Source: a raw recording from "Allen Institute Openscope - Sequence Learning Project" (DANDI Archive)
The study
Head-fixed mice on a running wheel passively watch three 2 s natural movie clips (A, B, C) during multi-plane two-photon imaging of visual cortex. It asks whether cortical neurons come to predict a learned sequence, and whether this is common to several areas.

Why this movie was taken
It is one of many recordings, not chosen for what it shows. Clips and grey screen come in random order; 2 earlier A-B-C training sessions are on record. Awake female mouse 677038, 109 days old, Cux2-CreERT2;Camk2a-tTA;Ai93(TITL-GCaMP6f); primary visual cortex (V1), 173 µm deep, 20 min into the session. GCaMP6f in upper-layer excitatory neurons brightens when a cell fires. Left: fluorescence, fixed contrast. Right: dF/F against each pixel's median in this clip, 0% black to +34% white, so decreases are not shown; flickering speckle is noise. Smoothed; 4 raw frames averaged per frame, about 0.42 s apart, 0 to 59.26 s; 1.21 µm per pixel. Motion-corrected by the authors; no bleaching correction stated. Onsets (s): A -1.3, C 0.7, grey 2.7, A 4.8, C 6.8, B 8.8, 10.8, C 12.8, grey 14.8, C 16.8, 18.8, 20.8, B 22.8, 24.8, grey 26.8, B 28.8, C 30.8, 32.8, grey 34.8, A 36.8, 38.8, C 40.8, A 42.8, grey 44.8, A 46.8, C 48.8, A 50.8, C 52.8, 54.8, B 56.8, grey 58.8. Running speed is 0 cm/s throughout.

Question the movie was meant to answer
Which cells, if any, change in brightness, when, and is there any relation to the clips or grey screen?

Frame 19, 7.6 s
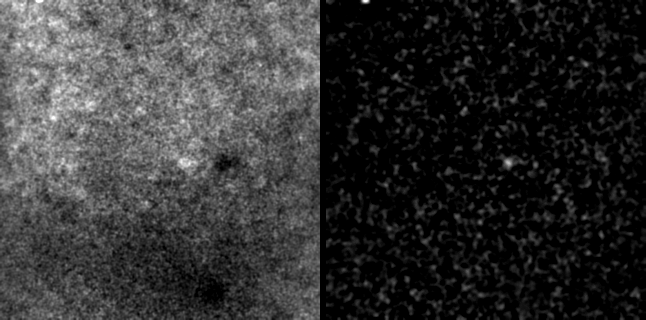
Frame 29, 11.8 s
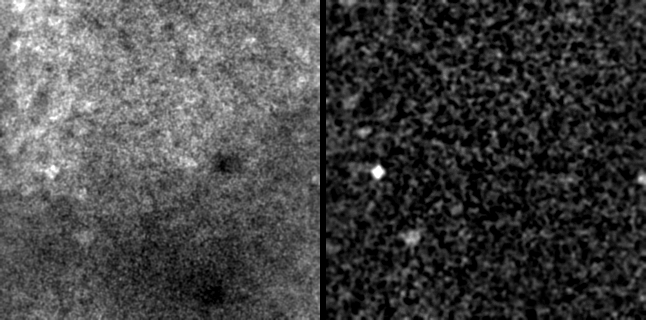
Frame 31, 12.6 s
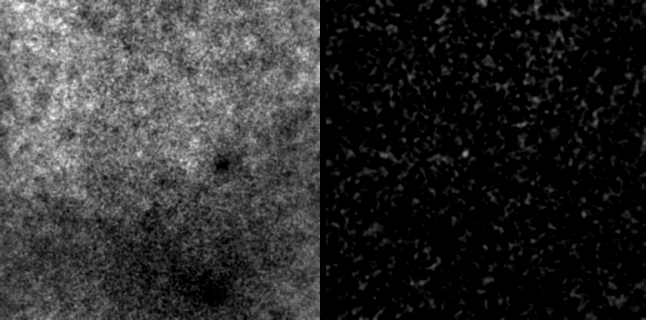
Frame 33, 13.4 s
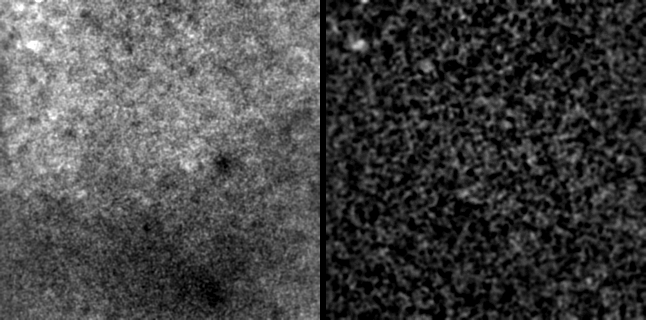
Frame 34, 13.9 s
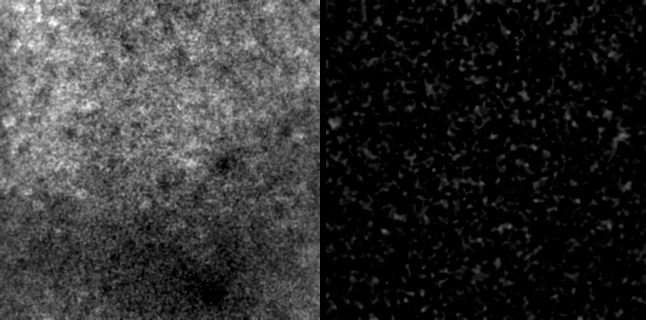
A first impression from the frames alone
The bottom-edge cell fires at A onset only when A follows grey. Seen: this source flashes 0.2-0.3 s into A at 5.0, 37.0 and 47.1 s. From the onset list, these are the three As known to follow grey. The notes record no flash in the As that follow A or C (38.8, 42.8, 50.8 s); what preceded the A at -1.3 s is unknown. It is not visible at grey-to-C (16.8 s) and is not recorded at grey-to-B (28.8 s). The notes described it as following A's first images and missed this split. Inference: A's first image may drive the cell only after contrast adaptation is released by grey, or when no preceding clip masks it. If training placed grey before A, a learned transition is also possible. Caveats: three against three, and frames fell at about 0.1 and 0.5 s in two of the non-grey As, so a very short flash could be diluted.

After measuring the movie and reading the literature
Cell's clip-start flash is stronger after grey
One mouse visual-cortex cell flashed about three times more strongly at the start of clip A in the three cases that followed a grey screen than in the three that followed another clip, but it was not seen at the same spot on two later days, and chance or ordinary effects of the preceding picture could explain it.

What cannot be tested comes first. This clip has six usable onsets of A, no eye data and 0.42 s frames; it cannot tell cause from chance. The effect did not repeat in either of two later movies of the same field.

A cell cut by the bottom edge of the V1 field responds in the first half second of clip A. Its three largest signals in 142 frames, +22 to +32%, are the three As that follow grey. In-plane motion and whole-field brightness do not account for them. The claim that it fires only after grey fails: the three As after a clip also give a small response as a group (p = 5e-5 against windows away from A), although one C-to-A response is near noise. What remains is that 3 of 3 grey-to-A responses exceed 3 of 3 clip-to-A responses, at a ratio of 0.36. The nearest pair is close (0.067 and 0.052), and p = 0.05 is the floor for such counts, with the split chosen after looking.

Averaging four raw frames is not the cause. An identical transient simulated at all six onsets never gave a ratio below 0.90, and two amplitudes fit better than one. This shows that these six responses differ, not why.

The same tissue was found in two later movies. At the cell's place, 0 of 3 grey-to-A, 0 of 3 clip-to-A and 0 of 10 training C-to-A onsets evoked a response. Natural-movie responses are known to come and go between sessions (PMC8397766, PMC8397750), and the cell may have left the plane, so this neither supports nor disproves the earlier result. Another A cell, matched in both later movies, ranged from none to 17.7 MAD over ten identical transitions, and answered C-to-A on day +7, missing its single A-to-A. In the main movie only 2 of 4 A cells were larger after grey.

I favour ordinary dependence on the preceding image, such as adaptation recovering during grey (about 50%, inferred), with chance variation almost as likely (about 42%). A learned grey-to-A link is unlikely, since training runs A-B-C without grey. The nearest known result is PMC2860500, where early responses differ after a blank or another pattern; what is left as new is one mouse cell and six trials. The record reports nothing on this and no source paper was found. The whole session at the raw frame rate would decide it.

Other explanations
1) Trial-to-trial gain variability that happened to split 3/3, about 42%. For: a control A cell (main x 82, y 194) ranged from none to 17.7 MAD over ten identical C-to-A onsets in the training movie; post hoc choice. Against: complete interleaved order; that cell's failures cluster late in its movie, so it is not a clean measure of random variability. 2) Eye position, pupil or arousal differing after grey, about 5%: not measured; running 0. 3) Learned grey-to-A transition, about 2%: training is A-B-C back to back, the opened training clip has only C-to-A; no direct test. 4) Frame averaging or sampling phase, under 1% as the whole cause: one identical transient put at all six onsets, with latency 0-0.63 s, decay 0.05-0.5 s and either timestamp convention, never gave a ratio of sums below 0.90 (peaks 0.72), against 0.36 seen. 5) Motion, edge, flicker or local-ring artefact, under 1%.

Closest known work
Nearest, PMC2860500 (opened): areas 17/18, multiunit; the same patterns after another pattern or after 250 ms grey; the early response depends on the preceding image. Same: blank-preceded against image-preceded onset. Differs: static patterns, electrical recording. Left as new: only one GCaMP6f cell in mouse V1, natural clips, 3 v 3 trials. PMC4537103 (opened): awake mouse V1, a preceding flash changes L2/3 responses to the next grating, with enhancement when orientations match. PMC8397750 (opened) and PMC8397766 (opened): natural-movie response episodes in mouse V1 change gain, or are gained and lost, across weekly sessions; compatible with 0 of 2 repeats, but not a test of preceding item. PMC12696618 (opened): ACC sequence plasticity reflects familiarity to the first item; another area, grey-separated sequences. PMC3789212 (opened, a check, but only references returned; abstract): contrast adaptation in mouse V1. PMC5298877 (not opened; abstract): adaptation in awake mouse V1 depends on relevance.

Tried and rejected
Averaging and sampling phase: simulated, rejected. Motion and global flicker: measured, rejected. Repeat at the same place: affine registration (image correlation 0.90 and 0.87, local 0.88 and 0.87); no A-onset response above 2.0 MAD in the ROI, and a neighbourhood search gave at most 4.4 z, not at A after grey, against 13.0, 11.0 and 8.7 in the main movie. The method does detect another A cell, matched within about 1 px between later movies, but that does not prove the edge cell was in the plane (166 v 173 µm; nominal 173 in both random-order movies). Population: the first version subtracted pre-onset signal, which can favour grey, so it was rerun without subtraction: grey mean larger in 13 of 18 candidates, or 12 of 17 without this cell, over the clips with at least 2 onsets of each kind. That uses noisy peaks, often one large trial, and low thresholds, so it is not claimed as a general effect; LM gave 0 candidates. Event counts by transition showed no clear grey effect.

